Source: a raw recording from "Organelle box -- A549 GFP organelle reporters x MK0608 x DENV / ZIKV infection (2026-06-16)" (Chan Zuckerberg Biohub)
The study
Live human lung adenocarcinoma A549 cells carrying a GFP organelle marker and an mCherry virus reporter are imaged with or without dengue or Zika virus, in the antiviral MK-0608 (blocks viral genome replication) or its solvent DMSO.

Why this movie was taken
One of 8 fields from well B1, uninfected with 30 µM MK-0608; it is a drug-only control for uninfected DMSO and dengue-infected wells. Fields of one well may overlap and are not independent replicates. Top left: GFP-SEC61B (endoplasmic reticulum), maximum projection, possibly not the cells' whole depth. Top right: label-free phase, one plane. Bottom left: mCherry pAL40, a dengue infection sensor; from general knowledge, not the record, such sensors are ER-anchored and enter the nucleus once cut by viral protease. Bottom right: merge, GFP green, mCherry magenta. Spinning-disk confocal, 0.353 µm per pixel. Only 4 frames, at 0, 6, 12 and 18 h after the first; cells can move, divide or detach unseen between them. Fluorescence is shown at gamma 0.7 with fixed contrast; the brightest parts can saturate. Bleaching, drift and focus are uncorrected.

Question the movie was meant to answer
Without virus but with MK-0608, how do the cells, the ER marker and the sensor's distribution look over 18 h, and does anything change?

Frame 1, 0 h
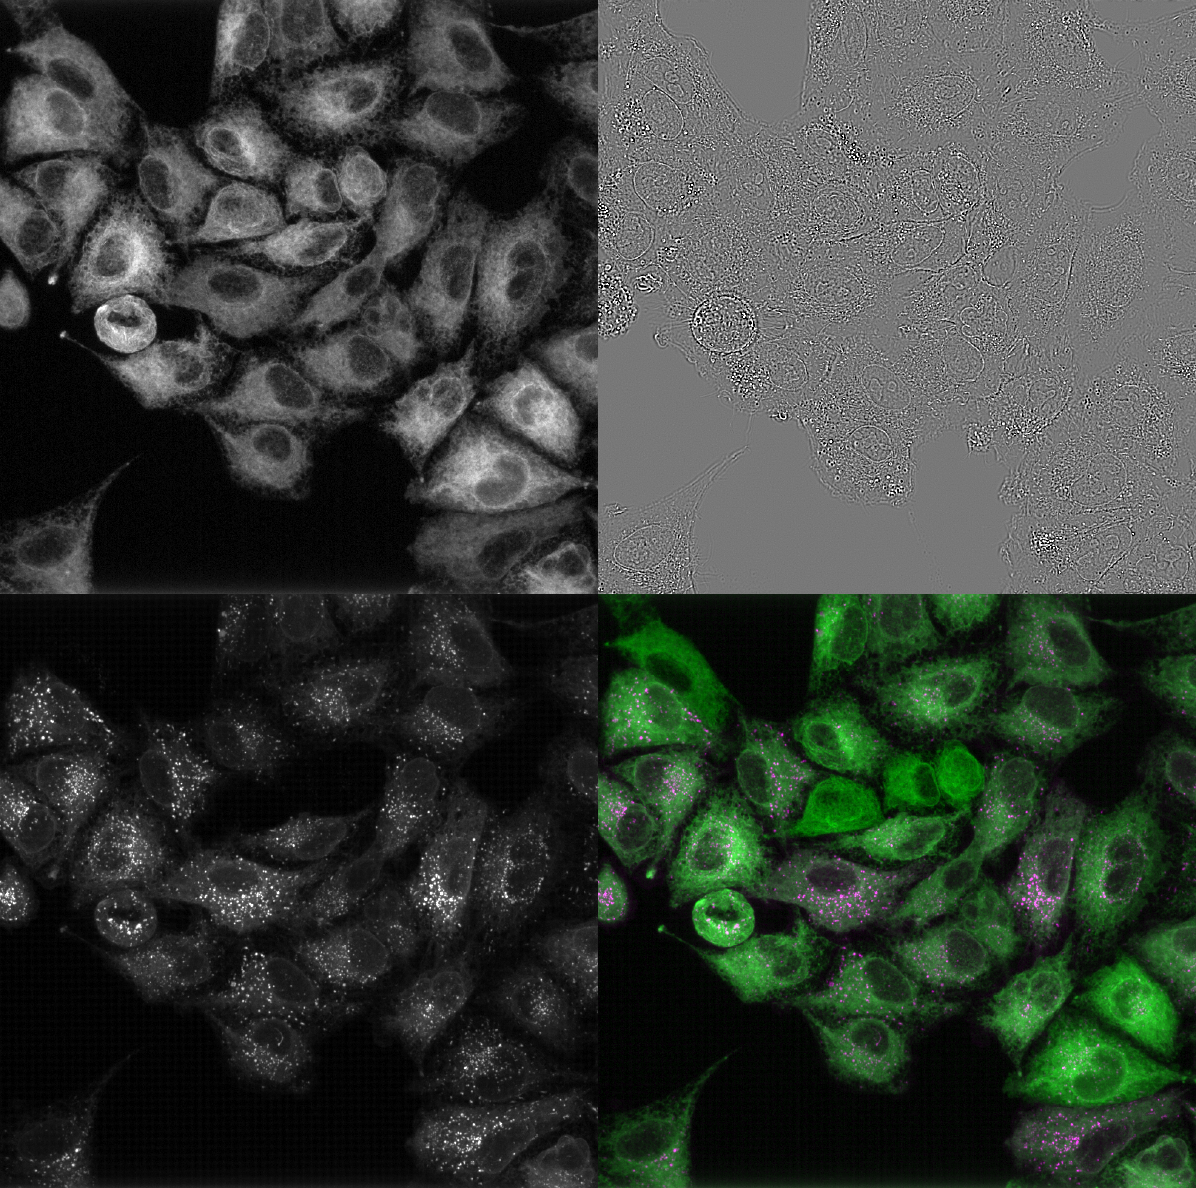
These A549 lung epithelial cells carry GFP-SEC61B, a tail-anchored subunit of the translocon that brings new proteins into the ER, so the marker traces the ER and the nuclear envelope continuous with it. The mCherry sensor should stay at the ER unless dengue protease cuts it and frees its reporter to enter the nucleus, as in a published flavivirus sensor of this kind (PMC9640912). MK-0608, a nucleoside analogue, blocks viral RNA synthesis. With no virus here, the well tests whether the drug alone disturbs the cells or mimics a sensor response.

At 0 h the cells look healthy, spread in a loose epithelial sheet that leaves about a quarter of the field bare. Their ER is dense around the nucleus and thins to a lacy periphery, with nuclear rims outlined. One cell has rounded up, its ER pushed aside from a central bar-shaped clearing, probably a metaphase plate, which suggests cells are still cycling. A few nuclei are already lobed.

The sensor is uncut by its distribution: it outlines nuclear rims like an ER protein, and nuclear interiors typically show about half the signal of the brighter cytoplasm around them. Bright perinuclear puncta accompany this faint ER-like signal. They are probably lysosomes, since mCherry keeps fluorescing there (PMC3931630), though aggregates are possible. Sensor levels vary, and three neighbouring SEC61B-positive cells show almost none, so they could not report cleavage.

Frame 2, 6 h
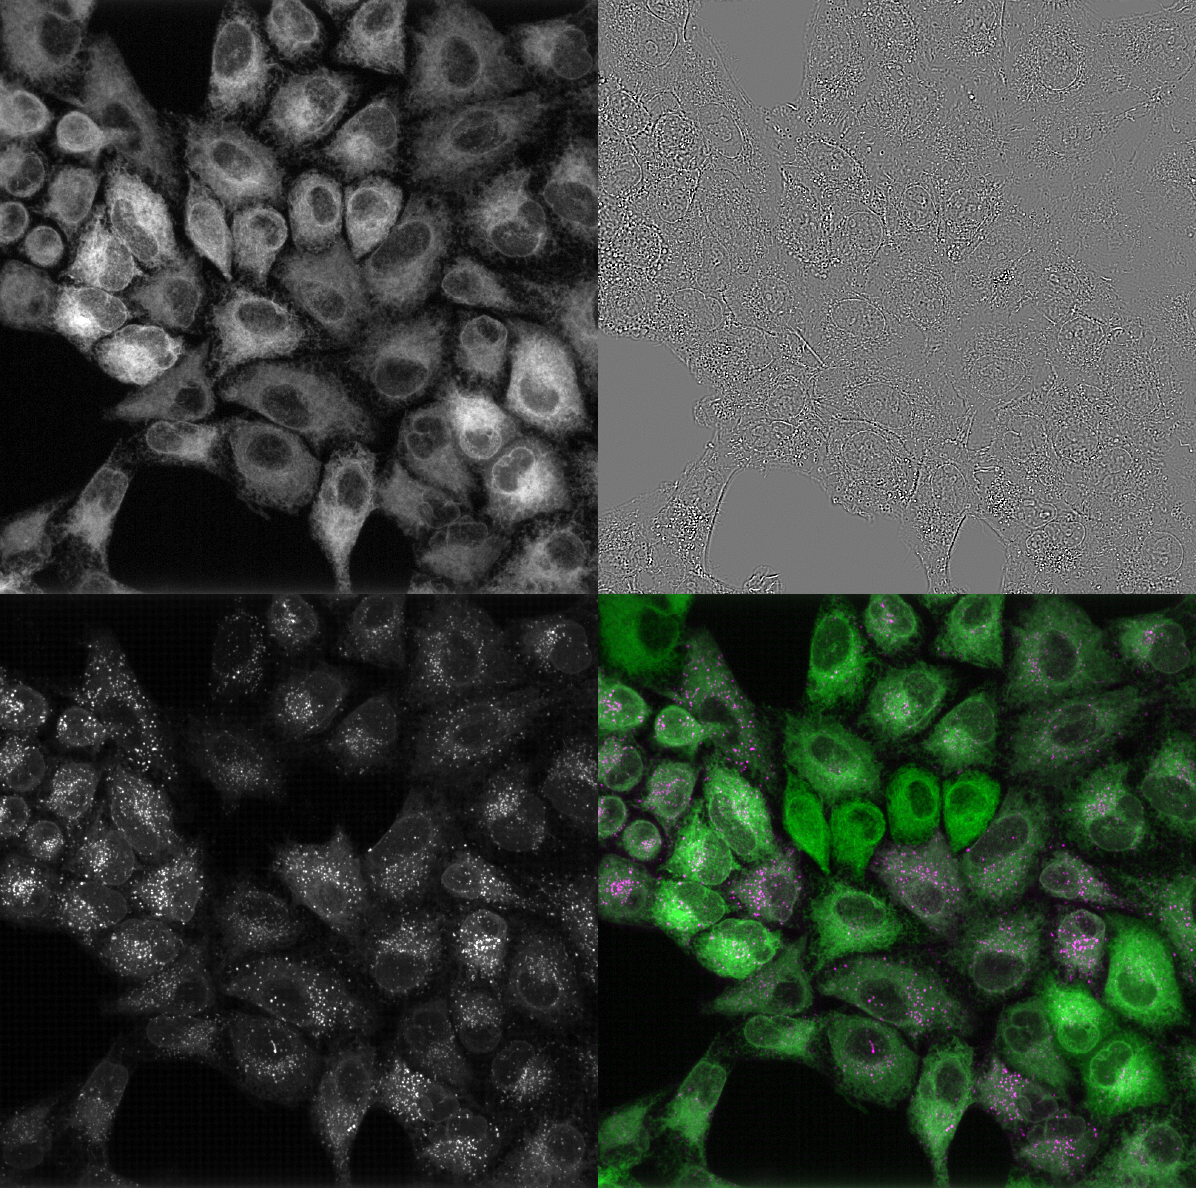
The cells keep moving and probably dividing in the presence of MK-0608: bare area has fallen from about a quarter of the field to about one seventh, and clearly more nuclei fill it. The rounded mitotic cell is gone. Four SEC61B-bright interphase cells now cluster near its former place; two of them could be its daughters, but it also had bright neighbours at 0 h, so they cannot be picked out. Better evidence comes from the sensor-poor cells: the compact group of three is now four, with their lack of sensor acting as a natural lineage tag, so one of them probably divided. Many small, rounded cells crowd one edge of the field, and at least one lies partly over a spread neighbour. They could be recent daughters, incomers or poorly spread cells, and 6 h gaps cannot separate these.

The ER stays perinuclear with a lacy edge and intact nuclear rims. About one nucleus in seven looks lobed, but some already did at 0 h, so this cannot be pinned on the drug.

The sensor still looks uncut, with puncta beside the nucleus and rims outlined. Many nuclear interiors now carry a haze as strong as the thinner cytoplasm around them. SEC61B signal over nuclei has risen in parallel, and that membrane protein cannot fill the nucleoplasm, so the haze is probably ER above and below the nucleus rather than released reporter. A sensor-bright streak over one nucleus was there at 0 h too, probably an aggregate or membrane fold.

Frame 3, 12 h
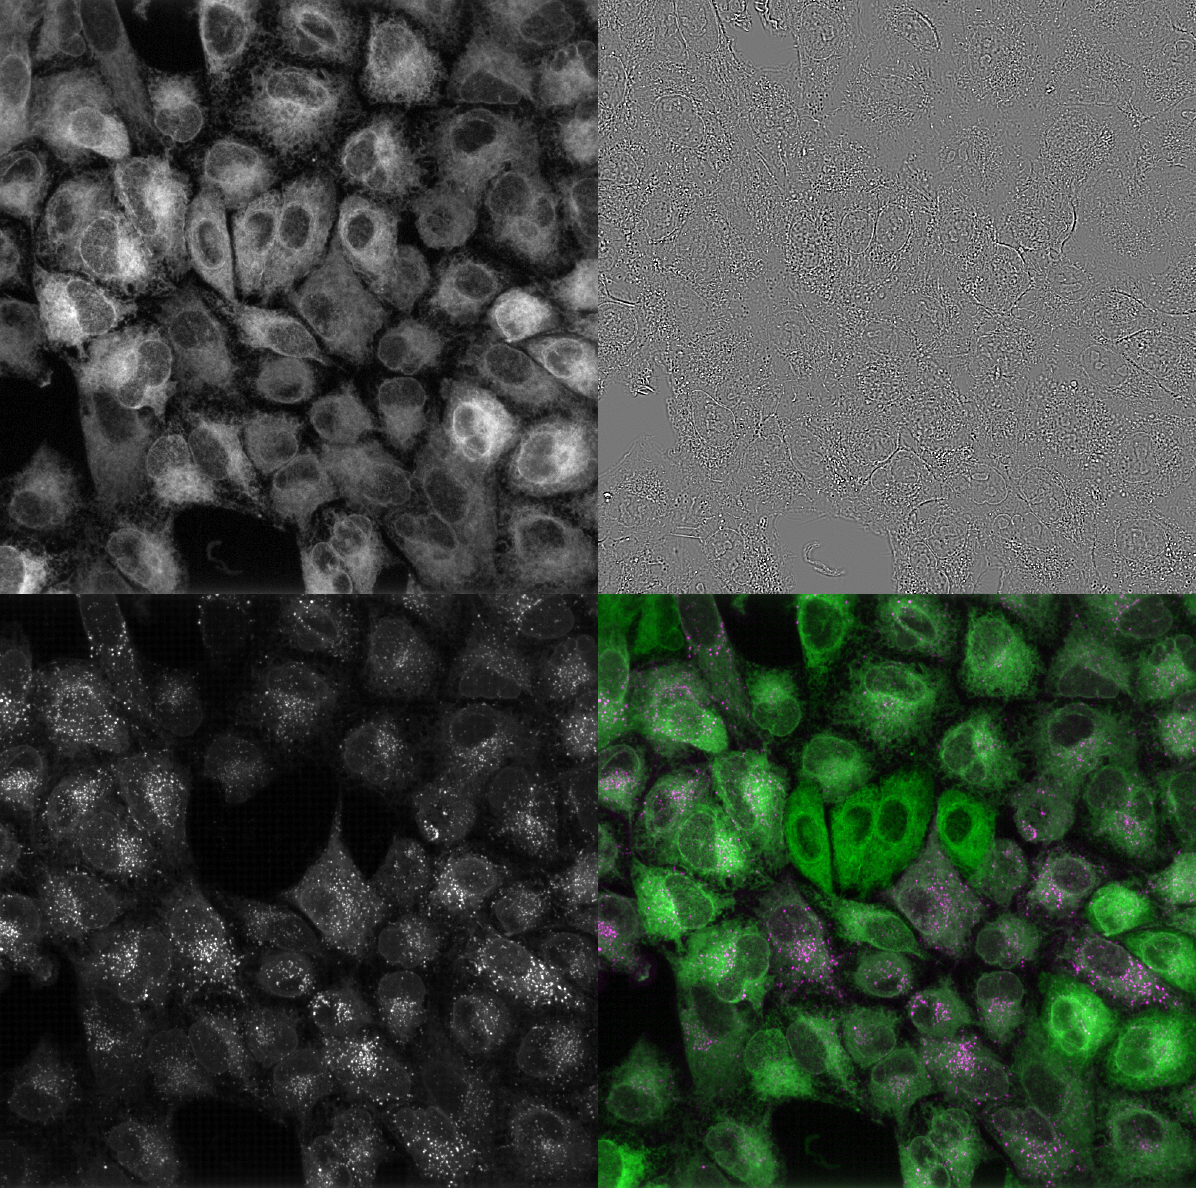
The A549 population keeps filling its space under MK-0608, probably by division and migration together. Bare area has dropped from about 15% of the field to about 5%, and beyond the sensor-poor group several compact cells now occupy ground that a few broad cells held at 6 h, a pattern expected after division. The small rounded cells along one edge have given way to larger, spread ones. They may have flattened, but they could also have moved away. One round cell without a clear nuclear rim may be in mitosis. It shows no chromosome-plate clearing and lacks the sharp round outline in phase that the 0 h mitotic cell had, so stress or a cell lying on its neighbours would fit as well.

The sensor-poor group still numbers four and still lacks sensor, so this looks like a stable, probably inherited loss of expression. Two of its cells now press so closely that their ER appears continuous.

Nuclear lobing is now commoner: roughly one nucleus in five is notched into lobes or split in the projection, against about one in ten at 0 h. Counts are small and scored by eye. Uninfected DMSO fields also contain lobed nuclei, so the shape does not need the drug.

Elsewhere the ER keeps its lacy edge. Sensor puncta stay clustered beside nuclei that show only the same weak haze as before, so nothing suggests cleavage.

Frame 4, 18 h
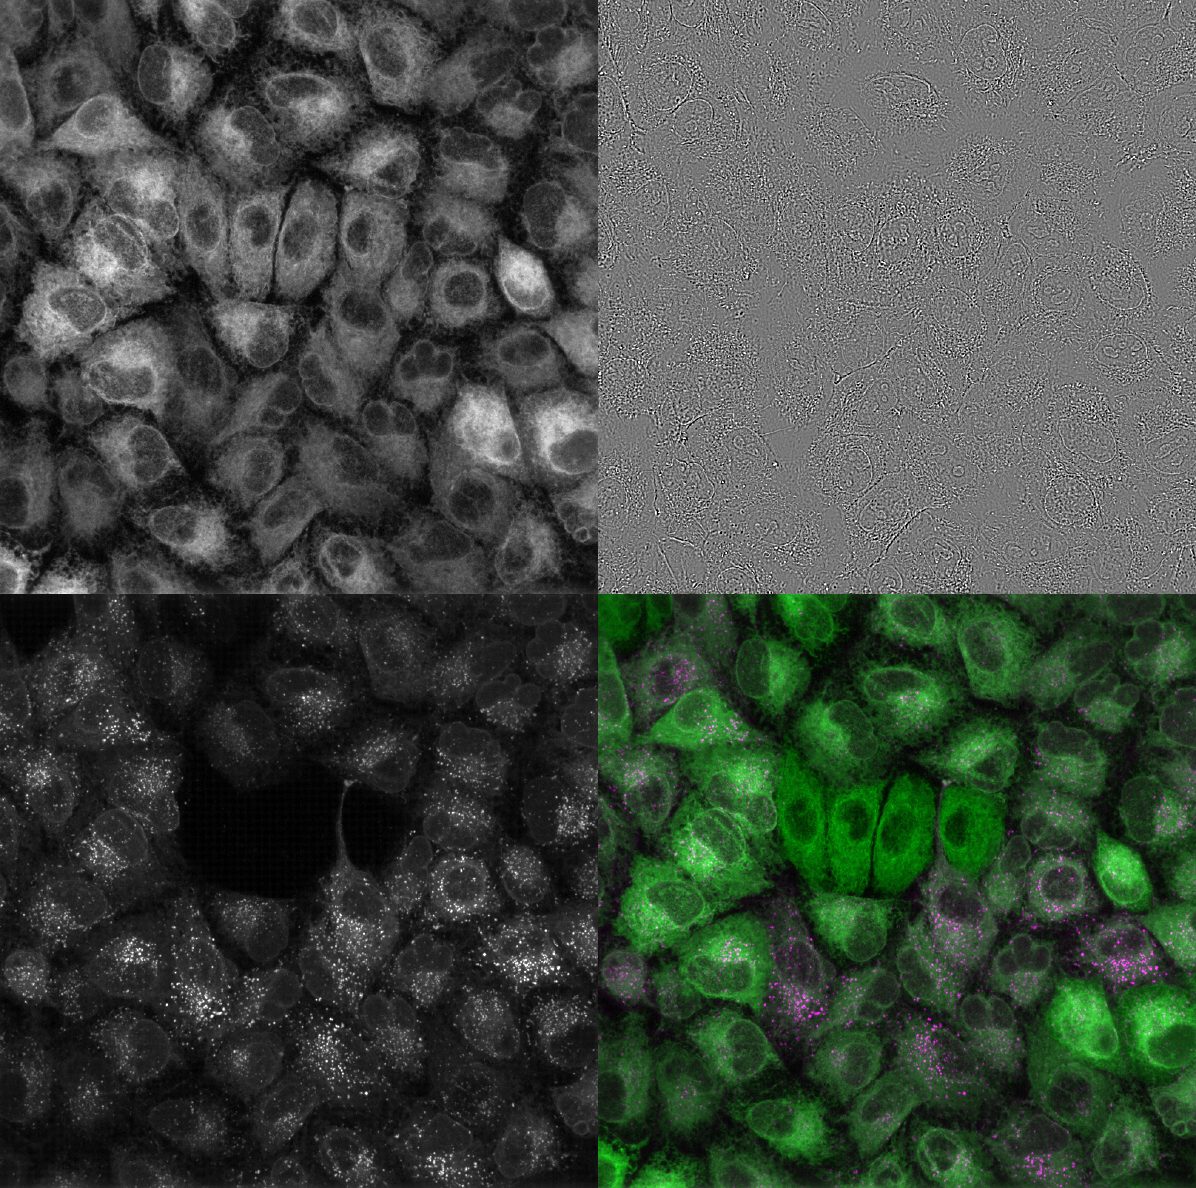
The A549 cells have now closed almost all their remaining space under MK-0608, with under 1% of the field left bare. Spread, SEC61B-positive cells cover the former gaps, which fits continued migration and probably division, though no cell is clearly mitotic here. The round cell seen at 12 h is no longer rounded, and its fate is unclear.

The four sensor-poor cells persist, side by side. The pair whose ER looked continuous is now split by a clear cleft, so they were overlapping or tightly apposed, not fused. A sensor-positive neighbour keeps a process wedged between two of them, drawn thinner as they spread.

Several nuclei in the middle of the sheet are conspicuously two- or three-lobed. Some cells in that region were already notched at 12 h and others looked rounder, but the gap between frames prevents matching them. Across the field lobing is no commoner than at 12 h, still about one nucleus in five or six. Lobed nuclei also occur in uninfected DMSO fields at this time, about 10 of 81 scored, so the drug is not required. Faulty mitosis, crowding or the cell line's own habit could explain them, and a modest drug contribution is not excluded.

The ER remains lacy, and sensor puncta still sit outside nuclei whose weak signal matches that in uninfected DMSO cells. Over 18 h, this field shows no sign of sensor cleavage, ER collapse or widespread cell loss.

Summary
GFP-SEC61B marks the ER and its continuation, the nuclear envelope, while the mCherry sensor should stay outside the nucleus unless viral protease cuts it. These cells had MK-0608 but no virus.

At 0 h the A549 cells formed a loose sheet leaving about a quarter of the field bare, and one rounded cell had an ER-free bar at its centre, probably a metaphase plate. By 6 h that rounded cell was gone and the field held more nuclei. A compact group of sensor-poor cells had gone from three to four, probably by one division. Bare area fell to about one seventh at 6 h, 5% at 12 h and under 1% at 18 h, probably through division and migration together, though no division was seen from start to finish.

Throughout, the ER stayed dense near the nucleus and lacy at the edge, with nuclear rims outlined. Sensor puncta stayed outside nuclei, which carried only a weak haze, probably ER above and below them. Lobed nuclei went from about one in ten at 0 h to about one in five at 12 h, without a further rise at 18 h; the counts are small.

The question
The movie answers this largely. All four frames show the drug-treated, uninfected cells keeping an organized ER with no widespread loss and no nuclear filling by the sensor. In a dengue-infected field without drug from the same experiment, the sensor fills most nuclei by 12 h, several times brighter than any haze here, so the readout works and its absence here is informative. MK-0608 therefore neither visibly mimicked a sensor response nor stopped the sheet from filling in.

Two uninfected DMSO fields also fill in over 18 h, show the same weak nuclear sensor signal and also contain lobed nuclei (about 10 of 81 scored, against 10 of 56 here at 18 h). Lobing therefore does not require the drug. One field here and two DMSO fields, one well each, cannot exclude a modest drug effect on lobing or growth rate. Four frames miss brief events and cell exchange, and a projection can hide small nuclear changes.

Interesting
1. Multi-lobed nuclei become commoner as the sheet fills, with some present at 0 h and in DMSO. Crowding, faulty mitosis or a trait of this line could explain them; drug stress is now less likely as the main cause. I am confident of the shapes but unsure of the increase. Blinded scoring across many density-matched fields, with DNA and lamin staining and frequent imaging, would help.

2. The sensor-poor cells stay together and sensor-poor from 0 to 18 h while still expressing SEC61B. This suggests inherited silencing or loss of the sensor gene, or a lineage that never received it. Persistence is clear, but shared ancestry is only probable. Sorting and cloning such cells, then measuring sensor DNA and mRNA, would distinguish these. Infecting them would test whether they escape detection.

3. Sensor puncta cluster beside nuclei in most cells in every frame, and in untreated cells too. They could be lysosomes holding mCherry, which keeps fluorescing there (PMC3931630), or aggregates. I lean moderately toward lysosomes. LAMP1 staining and blocking lysosomal acidification or autophagy would test this; overlap with LAMP1 would favour lysosomes.

